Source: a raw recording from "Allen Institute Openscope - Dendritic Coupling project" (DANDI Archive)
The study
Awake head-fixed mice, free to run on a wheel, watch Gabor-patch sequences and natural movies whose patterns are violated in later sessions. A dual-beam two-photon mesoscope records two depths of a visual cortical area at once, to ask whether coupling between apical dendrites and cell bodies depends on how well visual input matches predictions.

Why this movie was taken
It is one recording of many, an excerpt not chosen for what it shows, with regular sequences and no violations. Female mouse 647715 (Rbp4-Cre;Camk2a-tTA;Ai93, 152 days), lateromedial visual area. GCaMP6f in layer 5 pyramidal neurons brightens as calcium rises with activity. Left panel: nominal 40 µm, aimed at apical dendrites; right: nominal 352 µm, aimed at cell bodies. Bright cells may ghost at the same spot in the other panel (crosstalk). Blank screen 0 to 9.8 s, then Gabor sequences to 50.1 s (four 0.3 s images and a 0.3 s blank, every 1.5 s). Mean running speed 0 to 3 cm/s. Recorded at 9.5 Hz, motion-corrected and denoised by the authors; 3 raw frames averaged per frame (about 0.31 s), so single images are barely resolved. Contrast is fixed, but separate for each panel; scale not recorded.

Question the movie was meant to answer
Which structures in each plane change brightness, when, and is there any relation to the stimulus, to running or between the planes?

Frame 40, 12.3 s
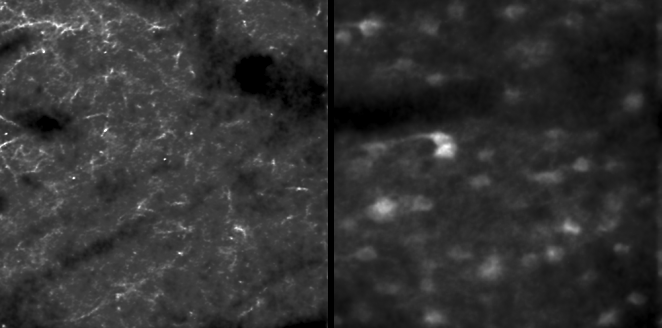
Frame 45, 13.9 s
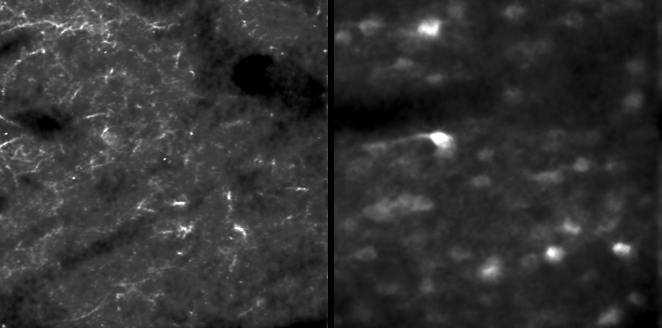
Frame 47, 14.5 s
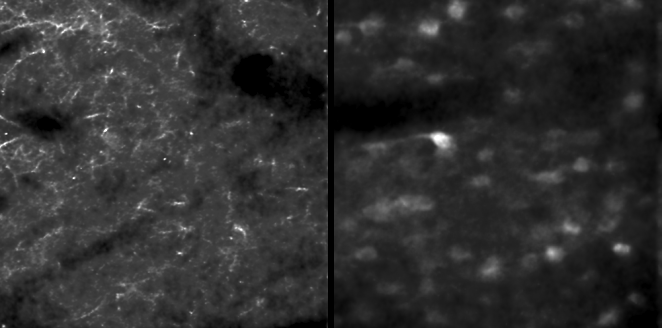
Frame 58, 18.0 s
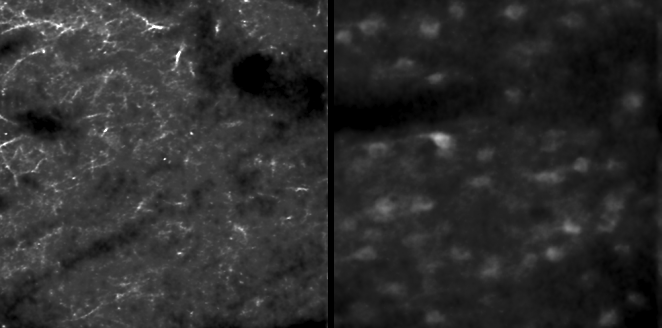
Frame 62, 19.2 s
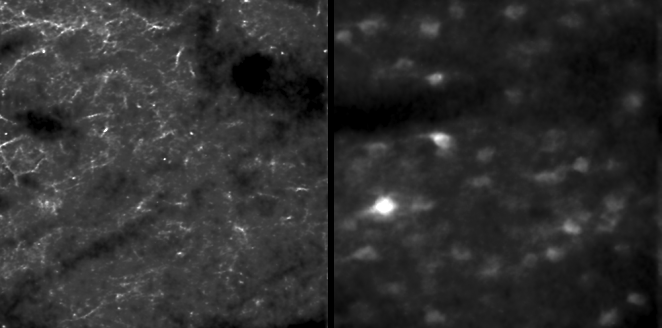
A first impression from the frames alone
One dendrite fires only in the last third of the image sequence, but in a minority of sequences. Seen and measured in the notes: all eight rises fall 1.0 to 1.4 s into a 1.5 s sequence, although most of the 27 sequences bring none; flashes are plain at 14.2, 15.4 and 18.6 s. Inference: the timing may be set by the late images or the closing blank, while a second factor, such as state, eye position or coincident feedback, decides whether it fires. A gated, expectation-like response in a tuft would be directly relevant to the prediction question, but a simple preference for a late image or an offset response is more economical. The reported chance level, about 1 in 100 after correction, is suggestive only, because the segment was noticed in the same data.

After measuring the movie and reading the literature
One dendrite flashes late in some picture sequences
A fine nerve-cell branch lit up in 8 of 27 repeats of a picture sequence, always near the end. A simple preference for the last picture or its disappearance would explain the timing, but why it skipped most repeats is untested.

One thin superficial dendrite beside a small vessel is silent while the screen is blank, then flashes in 8 of 27 picture sequences, each time starting about 1.0 to 1.4 s into the 1.5 s cycle. The observation stands. Without any threshold, four fifths of its brightening falls in a quarter of the cycle, and a blind scan picks out 1.50 s. Of 8 testable superficial structures it is the only one clearly locked; allowing for that choice, chance is about 4 in 1,000, though the branch was noticed in the same data. Image shift, ghosting, running and frame averaging do not account for it. Denoising may blur its onset.

The cause is not shown. Sorting sequences by orientation and changing the last image are the needed tests, and neither could be run. The related published stimulus fixes patch positions for each image and redraws the mean orientation for every sequence from four values. If the same rule holds here, a branch that prefers the fourth image at one orientation would fire late and only sometimes. Eight of 27 is compatible with that, and with much else. A search for other structures sharing the same responsive sequences found none, which supports neither an orientation gate nor a common state gate. Six of the eight responses came in the first 13 sequences while the baseline sank, so adaptation or focus drift may also contribute.

Is the trigger the last image or its disappearance? With a usual latency, five of eight rises are too late for the image's onset and three too early for the blank. I favour the image with a slower effective latency, because pooled rises in both clips of this mouse are fewest where a weak response to the blank would then land. This is a lean, not a demonstration.

The end of the sequence does not seem special. On the next day in the same mouse, 2 of 19 usable superficial structures, and marginally a third, lock to earlier phases, also in a minority of sequences. The branch itself was not found again. Three other mice offered only 12 testable superficial structures, none locked. An expectation signal is therefore the least economical reading, especially as the branch fires in the first sequence after the blank, but it is not excluded.

No paper on this dataset was found. The nearest, PMC10192216, describes plots of single V1 structures sequence by sequence, and orientation-selective layer 5 tufts are established. What remains is one clean example in area LM of a known kind of response.

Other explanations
1. Offset of D or response to the closing blank (about 27%). For: 5 of 8 onsets fit it with a normal latency. Against: 3 of 8 start too early; small pre-rises begin at 0.98-1.12 s, though denoising could spread these. 
2. Expectation or gated feedback (about 5%). Against: it fires in the first sequence after the blank; other dendrites lock to earlier phases; no running link. Neither pupil nor gaze was available, so not excluded. 
3. Why it fails in 19 of 27: adaptation, eye position, state or focus drift may act instead of orientation. For: 6 of 8 responses come early and the baseline sinks. Not exclusive with the main reading. 
4. Chance selection (about 5%): familywise p = 0.004, but chosen in the same data; the next-day locking makes it less likely. 
5. Artefact (about 3%): shift, ghosting and running did not match; averaging three raw frames does not create locking; the excerpt covers only 480 of 37,456 raw frames; the authors' denoising can blur onsets but was not itself testable.

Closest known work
NEAREST: PMC10192216 (opened in passages). Same: GCaMP6f, dendrites and somata, A-B-C-D-blank sequences, single ROIs shown sequence by sequence. Differs: V1, one plane at a time. Left as new: one example in area LM confined to the D/blank phase, with failures in 19 of 27 sequences. 
PMC10860604 (opened in passages): same stimulus family, orientation random per sequence, Gabor-image responses decoded mostly above chance; V1 and violation focus. 
PMC6974354 (opened in passages): L5 tuft responses in awake mouse V1 with orientation selectivity, correlated across the tuft; gratings, V1. 
PMC12094227 (abstract seen in search only): visual omissions gave no discernible spiking in visual cortex; active task, different design.

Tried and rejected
Matching soma: best rise correlation 0.45, at a soma with no consistent rises. The soma at x97, y28 also fires late (5 rises, R 0.87) but does not follow the segment. No familywise locking of deep cells in the main movie (p = 0.17) or on day 153 (p = 0.12); one deep structure in 655580 locks at 0.55 s (5 rises, familywise p = 0.0025, 2 tested). Shared gate across structures: none found. Between the three day-153 dendrites, sequence amplitudes correlate only weakly (0.16, 0.28, 0.33). Pooled phase is only mildly late in the main movie: 17, 30, 26, 32, 38. Main x84 y6 (p = 0.026) failed the period scan, best 2.34 s; so did day-153 x118 y61, best 2.62 s. Sub-frame fits depend on the model and put one two-step rise at phase 0.10. Same branch on other days not found. Ghosting, image shift and running rejected.

